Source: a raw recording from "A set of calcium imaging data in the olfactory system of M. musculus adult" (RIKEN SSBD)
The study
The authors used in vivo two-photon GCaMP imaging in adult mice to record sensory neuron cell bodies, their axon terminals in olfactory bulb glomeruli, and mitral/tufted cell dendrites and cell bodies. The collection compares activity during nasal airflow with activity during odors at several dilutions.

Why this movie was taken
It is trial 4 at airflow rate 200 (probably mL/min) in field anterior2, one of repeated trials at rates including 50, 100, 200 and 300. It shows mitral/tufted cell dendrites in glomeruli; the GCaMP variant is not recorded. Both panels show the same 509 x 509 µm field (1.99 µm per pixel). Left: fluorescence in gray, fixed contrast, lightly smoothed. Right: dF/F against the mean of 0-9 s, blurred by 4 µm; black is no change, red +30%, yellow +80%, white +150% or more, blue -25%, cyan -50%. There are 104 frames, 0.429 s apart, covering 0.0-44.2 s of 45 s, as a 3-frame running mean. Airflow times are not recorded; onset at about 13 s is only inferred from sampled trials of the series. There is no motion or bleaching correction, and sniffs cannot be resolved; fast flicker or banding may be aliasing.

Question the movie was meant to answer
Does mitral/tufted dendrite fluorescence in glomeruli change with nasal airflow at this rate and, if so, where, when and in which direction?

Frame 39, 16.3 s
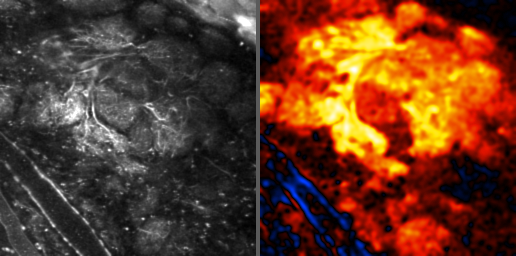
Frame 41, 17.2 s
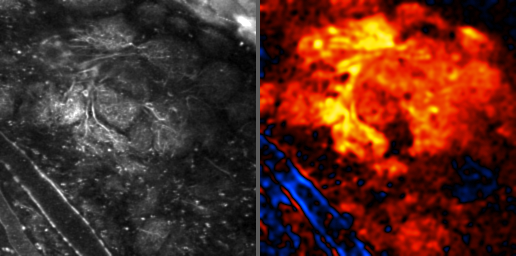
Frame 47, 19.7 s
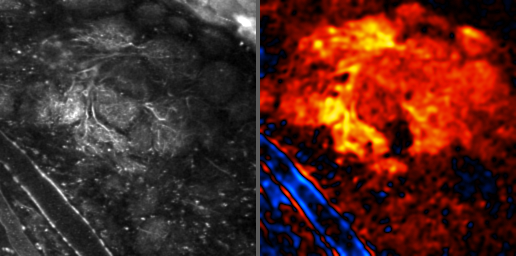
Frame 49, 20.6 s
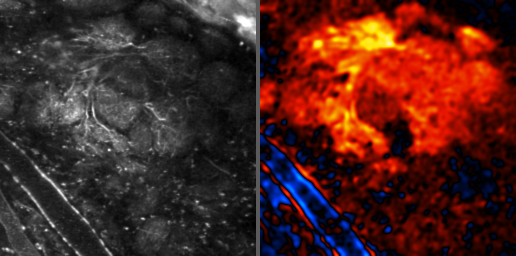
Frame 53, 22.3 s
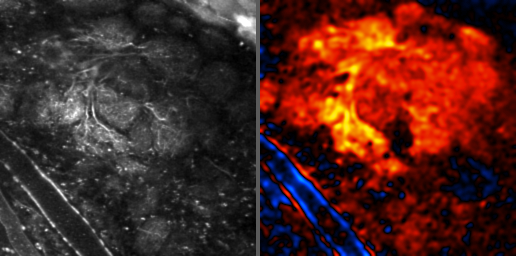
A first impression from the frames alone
The upper offset cell stays inactive inside strongly excited neuropil during flow, then fires after the drive collapses. Seen: through the plateau (about 16-23 s), a small sharp gap near or below baseline sits beside the strongly raised shafts. By eye it matches the place where the upper cell body brightens from 24.9-26.2 s and stays bright to about 30 s. It is only weakly raised even at the surge peak (15.0 s). The indicator works in this cell, because it later reaches about +50%, and surrounding haze should raise its signal rather than lower it. Earlier notes recorded the offset firing but not this silence during flow. Inference: the cell is held down by inhibition during flow and released afterwards. It could instead lack flow input and have a separate delayed drive. Offset responses are known in juxtaglomerular neurons, but a cell silent amid this much excitation, then firing in order after its neighbor, is worth following.

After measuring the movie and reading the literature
A cell quiet during airflow fires afterwards
In a mouse smell centre, one cell stayed near its resting level through most of a strong airflow response around it and brightened for about five seconds once that response ended, in four of four repeats at the same flow rate.

Three tests this claim needs could not be made: flow duration was not varied, membrane voltage was not recorded, and the cell was not identified. What follows is therefore a calcium pattern in one cell, not a mechanism.

During airflow most of this field of mitral/tufted dendrites lights up and then holds a plateau. One cell body above the central cluster joins little. The first reader's gap is this soma: resting cell, plateau hole and later bright body coincide. In the main trial it is at +0.04 at 18-22.3 s with its surround at +0.67, then at +0.90 at 26-30 s with the surround back to +0.03. The lower neighbor is active throughout flow and peaks at 24.9 s, before the upper cell half-rises at 25.3 s.

Near-flat plateau is seen in 4 of 4 trials at 200, and the burst in 6 of 6 movies. Outlines drawn from another trial or tightly from the resting image keep the result; the loosest resting outline, which takes in surrounding pixels, raises the plateau to +0.17 to +0.19. At 300 the soma is mildly raised (+0.18), and at 100 the surround is itself weak, so the silence is specific to what was counted at 200. Burst size runs from +0.21 to +1.89 with rate, but 100 and 300 are one trial each. Frame averaging, smoothing and display clipping could not produce the pattern; motion is small and puncta stay sharp, though a small axial shift is not excluded.

Inhibition is weaker than the pattern. In the 200 average the soma rises less, relative to its surround, than 60 of 61 bright objects in active neuropil, but in single trials 1 to 4 objects were as low, and at 300 six of 81. Its raw signal does not clearly fall below rest, and the largest burst follows a raised plateau. A separate late drive is nearly as likely; the central glomerulus stays mildly active after flow and tracks the cell.

The nearest opened paper, PMC3578271, already reports juxtaglomerular OFF responses and rebound after odor. Clean air can suppress superficial tufted cells (PMC6597857). A survey with no OFF responses in almost 1000 external-tufted cell-odor pairs (PMC4219419) makes the cell's identity worth testing. What is left is one airflow-evoked case. The source paper was not available, so whether it shows this is unknown. The decisive test is varied flow duration, with voltage or patch recording under GABA block.

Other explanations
1. Little flow input plus a separate delayed excitation (late glomerular or centrifugal drive): about 40%. For: raw plateau at rest, central glomerulus active late, burst at 100 without distinctive silence. Against: lower than nearly all comparison objects in the average.
2. Delay timed from flow onset rather than offset: about 10%. Neuropil falls at the same time (24.0-24.5 s) in all six movies and the cell's half-rise follows by 1.2-2.2 s, so onset and offset timing cannot be separated.
3. Focus or motion: about 3%. Against: small shifts, stable puncta, sharp neighbouring soma. For: plateau pattern correlations fall, probably from active processes; small axial movement not excluded.
4. Gap is a capillary or another cell: about 2%. Against: coincidence of plateau hole, resting body and burst.
5. Surge rise is haze: likely, unproven. Soma/ring 0.49, within the static-object range 0.38-1.59. A short true onset response would make this an ON-then-OFF cell.

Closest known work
Nearest: PMC3578271 (opened). Juxtaglomerular neurons in vivo; 3% of 1073 responding cells had OFF and 12% INHIBITED responses to odor; 4 of 7 inhibited cells recorded electrically rebounded. Same: offset calcium rise; inhibition and rebound known. Different: odor, chemical dye, mixed cell types, duration varied. Left as new: one airflow-evoked OFF-type cell in mitral/tufted-labelled tissue.
PMC4219419 (opened): no OFF responses in almost 1000 external-tufted cell-odor pairs, rare in glomerular interneurons, occasional in mitral cells. Present cell's type is unshown, so no contradiction is claimed.
PMC6597857 (opened): superficial tufted cells can be suppressed by inhaled clean air; no offset burst in the passages read.
PMC6397952 (opened): mitral/tufted spikes signalling odor concentration decrements.
PMC6620393 (opened): rat slice; external tufted cells burst on release from hyperpolarization. Mechanism lead only.
PMC8059884 (opened): mitral/tufted suppression usually mirrored in glutamate input, against lateral inhibition.
PMC13116878 (opened): discusses airflow-driven glomerular activity; no offset cell in the passages read.

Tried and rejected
Neuropil subtraction as proof of suppression: rejected. At 200 it gives -5% to -14%, but the scale is assumed; with other leak factors the deficit at 200 is 0.6-9.7%, and at 300 and 100 it can reverse to a rise.
Silence predicting burst size: rejected; 300 has the largest burst and a raised plateau.
'Lower than all 48 static objects': narrowed, because the selection dropped a drifting punctum at y94, x75; with it, 60 of 61.
Lateral motion and gross defocus: rejected.
Processing: the 3-frame mean blurs timing by about 1 s and could not make a five-second burst or ten-second silence. Light smoothing lets neighbours leak in, which would hide silence rather than make it. Four-trial averaging did not create it, as single trials show it. Display clipping lowers burst peaks. dF/F choice of baseline cannot explain the ring-soma difference.
Other offset cells: only the upper and lower somata stood out among the 15 strongest post-flow spots.

